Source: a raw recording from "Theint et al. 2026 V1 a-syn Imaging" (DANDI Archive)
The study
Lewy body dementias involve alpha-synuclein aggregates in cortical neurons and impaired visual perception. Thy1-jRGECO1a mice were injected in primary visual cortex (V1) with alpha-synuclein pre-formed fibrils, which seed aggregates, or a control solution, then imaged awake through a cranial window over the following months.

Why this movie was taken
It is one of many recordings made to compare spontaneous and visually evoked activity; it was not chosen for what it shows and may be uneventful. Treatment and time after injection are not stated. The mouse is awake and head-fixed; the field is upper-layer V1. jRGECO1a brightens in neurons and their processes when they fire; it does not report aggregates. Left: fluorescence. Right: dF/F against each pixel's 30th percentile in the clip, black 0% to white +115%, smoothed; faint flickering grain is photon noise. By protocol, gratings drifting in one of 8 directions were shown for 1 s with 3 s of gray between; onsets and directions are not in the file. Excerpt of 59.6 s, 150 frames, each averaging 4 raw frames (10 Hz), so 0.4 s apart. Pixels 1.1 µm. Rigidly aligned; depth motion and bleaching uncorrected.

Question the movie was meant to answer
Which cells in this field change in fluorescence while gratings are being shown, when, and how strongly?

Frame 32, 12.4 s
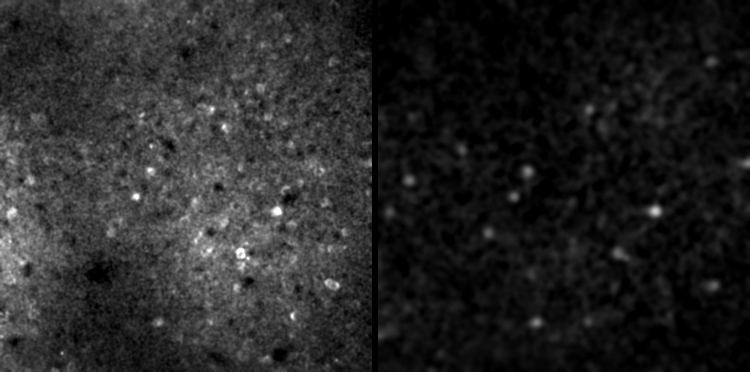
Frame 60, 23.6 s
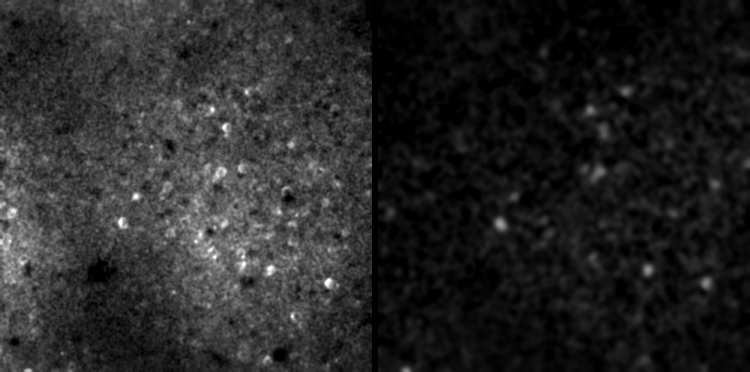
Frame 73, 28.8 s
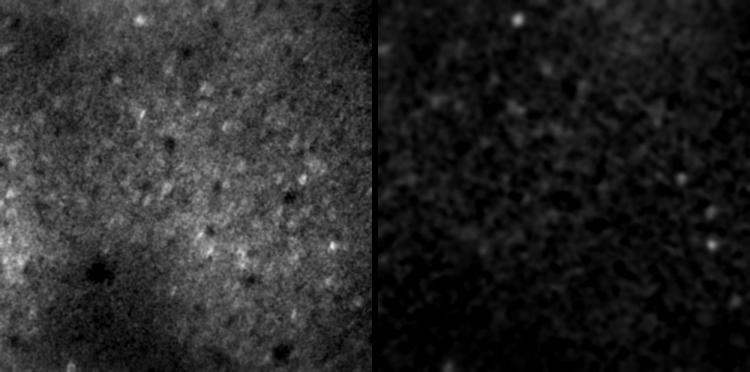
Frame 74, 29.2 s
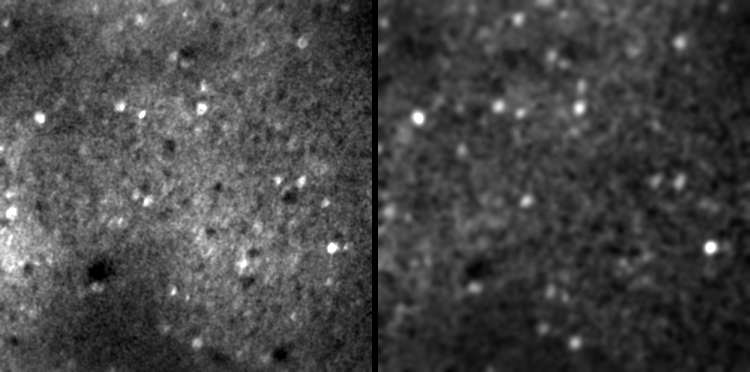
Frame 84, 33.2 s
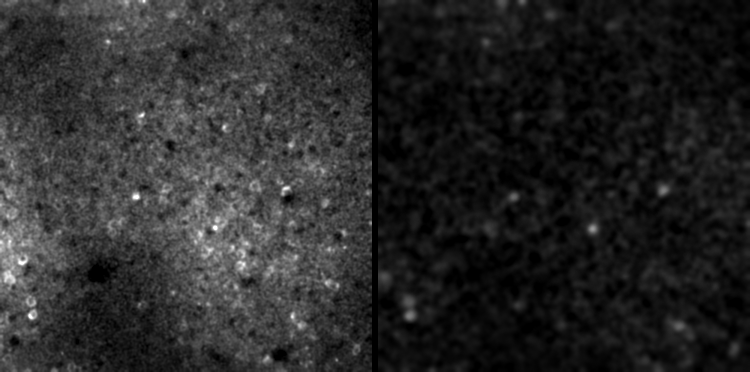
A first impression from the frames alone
Individual neurons repeat the same list of responding beats in both 32 s halves of the clip. Count the 4 s beats from 1.2 s as beat 1. The lower-left pair fires together on beats 2, 3 and 7 (5.2, 9.2, 25.2 s), then on beats 10, 11 and 15 (37.2, 41.2, 57.2 s). This is the same list shifted by eight beats. In the kymograph the upper-central soma rises on beats 2, 3, 6 and 7, then on 10, 11, 14 and 15, weakly on 15. It adds extra signal on beat 8 and weakly on beat 12, both during plane shifts. Eight directions in a fixed order would give an eight-beat repeat. An orientation-tuned cell would also repeat at four beats, and responses on consecutive beats suggest that successive directions are neighbours. The notes pooled this as similarity at 16 and 32 s; the per-cell lists make a sharper prediction. Exceptions are one lower-left member firing alone at 33.6 s and weakly at 13.6 s. The pattern was found post hoc in few cells.

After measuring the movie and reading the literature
Visual neurons repeat an eight-step response list
In one mouse shown moving stripes, many visual-cortex cells responded on the same beats of a 4-second rhythm in both halves of one minute, as expected if eight stripe directions came twice in the same order, but a similar recording from another mouse did not show this.

Two decisive tests could not be run: the stimulus log, and the pair's predicted responses on beats 18, 19 and 23, which lie outside the excerpt. What follows is therefore about repetition within one clip; its cause is inferred.

Neurons in mouse visual cortex prefer particular stripe orientations, so if the same gratings come twice in the same order, each cell should respond at the same places in both runs. The first reader saw this in three cells, and all three do it. The lower-left pair peaks on beats 2, 3 and 7 and again on 10, 11 and 15; the upper-central cell on 2, 3, 6 and 7, then 10, 11, 14 and weakly 15. There are exceptions: one member of the pair is active on beats 4 and 9 without its partner, the other on 13.

The repeat is field-wide. Across 258 spots, patterns eight beats apart resemble each other (0.19; other lags at most 0.045), unchanged without the named cells. All 7 of 7 beat pairs are positive. Of the 65 most active cells, 56 have positively correlated halves and 37 exceed 0.5; mis-shifting the match leaves 2-9. Cell by cell the evidence is thinner: 18 of 65 pass an individual test, where three are expected. The similarity peaks at 32.0 s, is absent in the middle of the gray periods, and holds in every half of the image. Motion regression leaves it at 0.20, and no frames are copied. Image quality has a mild 32 s correlation of its own, so a small contribution from movement remains possible.

A weaker repeat at four beats fits directions sharing an orientation. Beats two steps apart are least alike, as for orthogonal stripes. But 45 and 135 degree steps fit equally and one non-sequential order fits slightly better, so neighbouring directions on successive beats are not shown.

The other movies count against a general rule. Neither of two grating movies has the repeat. One has just as strong a 4 s rhythm, and noise added to the main movie to match its structure still left the repeat detectable in 30 of 30 simulations. Its patterns may recur in another order. The three spontaneous movies lack the rhythm, as they should.

The best explanation is ordinary tuning plus a repeated stimulus order in this recording, perhaps fixed or seeded for the session. The record gives eight directions without an order, and the source paper could not be opened. Repeatable tuned responses in this mouse line are published (PMC6181368), and ordered grating sequences are a known design (PMC9981605). What is left is practical: this file's missing schedule can be partly recovered from its cells.

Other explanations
1. A non-sequential order fixed or seeded for this session and replayed each cycle: predicts the same eight-beat repeat; it is a form of the best explanation, not separable here. It would sit well with rec_16236258 lacking the repeat.
2. Independently randomised blocks that happened to match: an identical order is 1 in 40,320; a partial match is less rare and pair 3-11 is weak. The missing repeat in rec_16236258 raises this somewhat. About 6%.
3. Periodic plane motion or arousal: survives motion regression, 4 of 4 clean pairs, all four image halves; but image similarity has its own 32 s correlation of 0.30, so a small contribution is not excluded. Running and pupil are not recorded here. About 3%.
4. Post hoc coincidence in three cells: rejected, unchanged without them.
5. Processing: duplicated or spliced frames are excluded (0 identical frames; pixel-noise correlation at 32 s 0.003). 4-frame averaging makes a beat exactly 10 frames but cannot make cell-specific lists; rigid alignment and fixed contrast cannot either. The excerpt limits the evidence to 7 pairs.
6. Neuropil leak: surrounding rings also repeat at lag 8 (0.30, p = 0.0002), but somata are ring-subtracted; some tuned surround and over-subtraction may mix in. It changes which elements carry the repeat, not its presence.
7. Internally generated replay: about 1-3%, not needed.

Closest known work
PMC6181368 (opened at passages), nearest: Thy1-jRGECO1a mice, V1 layer 2/3, eight drifting directions; the Fig. 3b caption describes single trials and averages of 5 trials for three tuned neurons. Same: indicator, area, stimulus class, repeatable direction-specific responses. Differs: anaesthetised, known directions. Left as new: only that this file's hidden order can be partly read from its cells.
PMC9981605 (opened at passages): mouse V1, random or rotating grating orders; shows ordered sequences are a known design and that unexpected orientations raise gain. Differs: tests expectation, knows the order.
PMC7092962 (opened at passages): many layer 2/3 cells respond over repeated grating trials, with longer stimuli and blanks.
PMC8643497 (search opening only): cortical dysfunction after alpha-synuclein seeding; not about stimulus order.

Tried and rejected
Named-cell coincidence (same value without them). Motion (regression and clean pairs). Copied frames (0 identical, noise correlation 0.003 at 32 s). Mis-shifted matches (2-9 of 65 active cells above 0.5 against 37). Slow-trend removal on all movies gave nominally low lag-8 shuffle p values in two spontaneous movies (0.13 and 0.06), broad in phase and without a 4 s rhythm; undetrended their p values are 0.30 and 0.99. Beat shuffling is not a valid null for slow fluctuations, so the shuffle p alone is not trusted; the narrow 32.0 s peak and its phase locking carry the case. A fixed order across the dataset: came out against, in the one informative other movie.

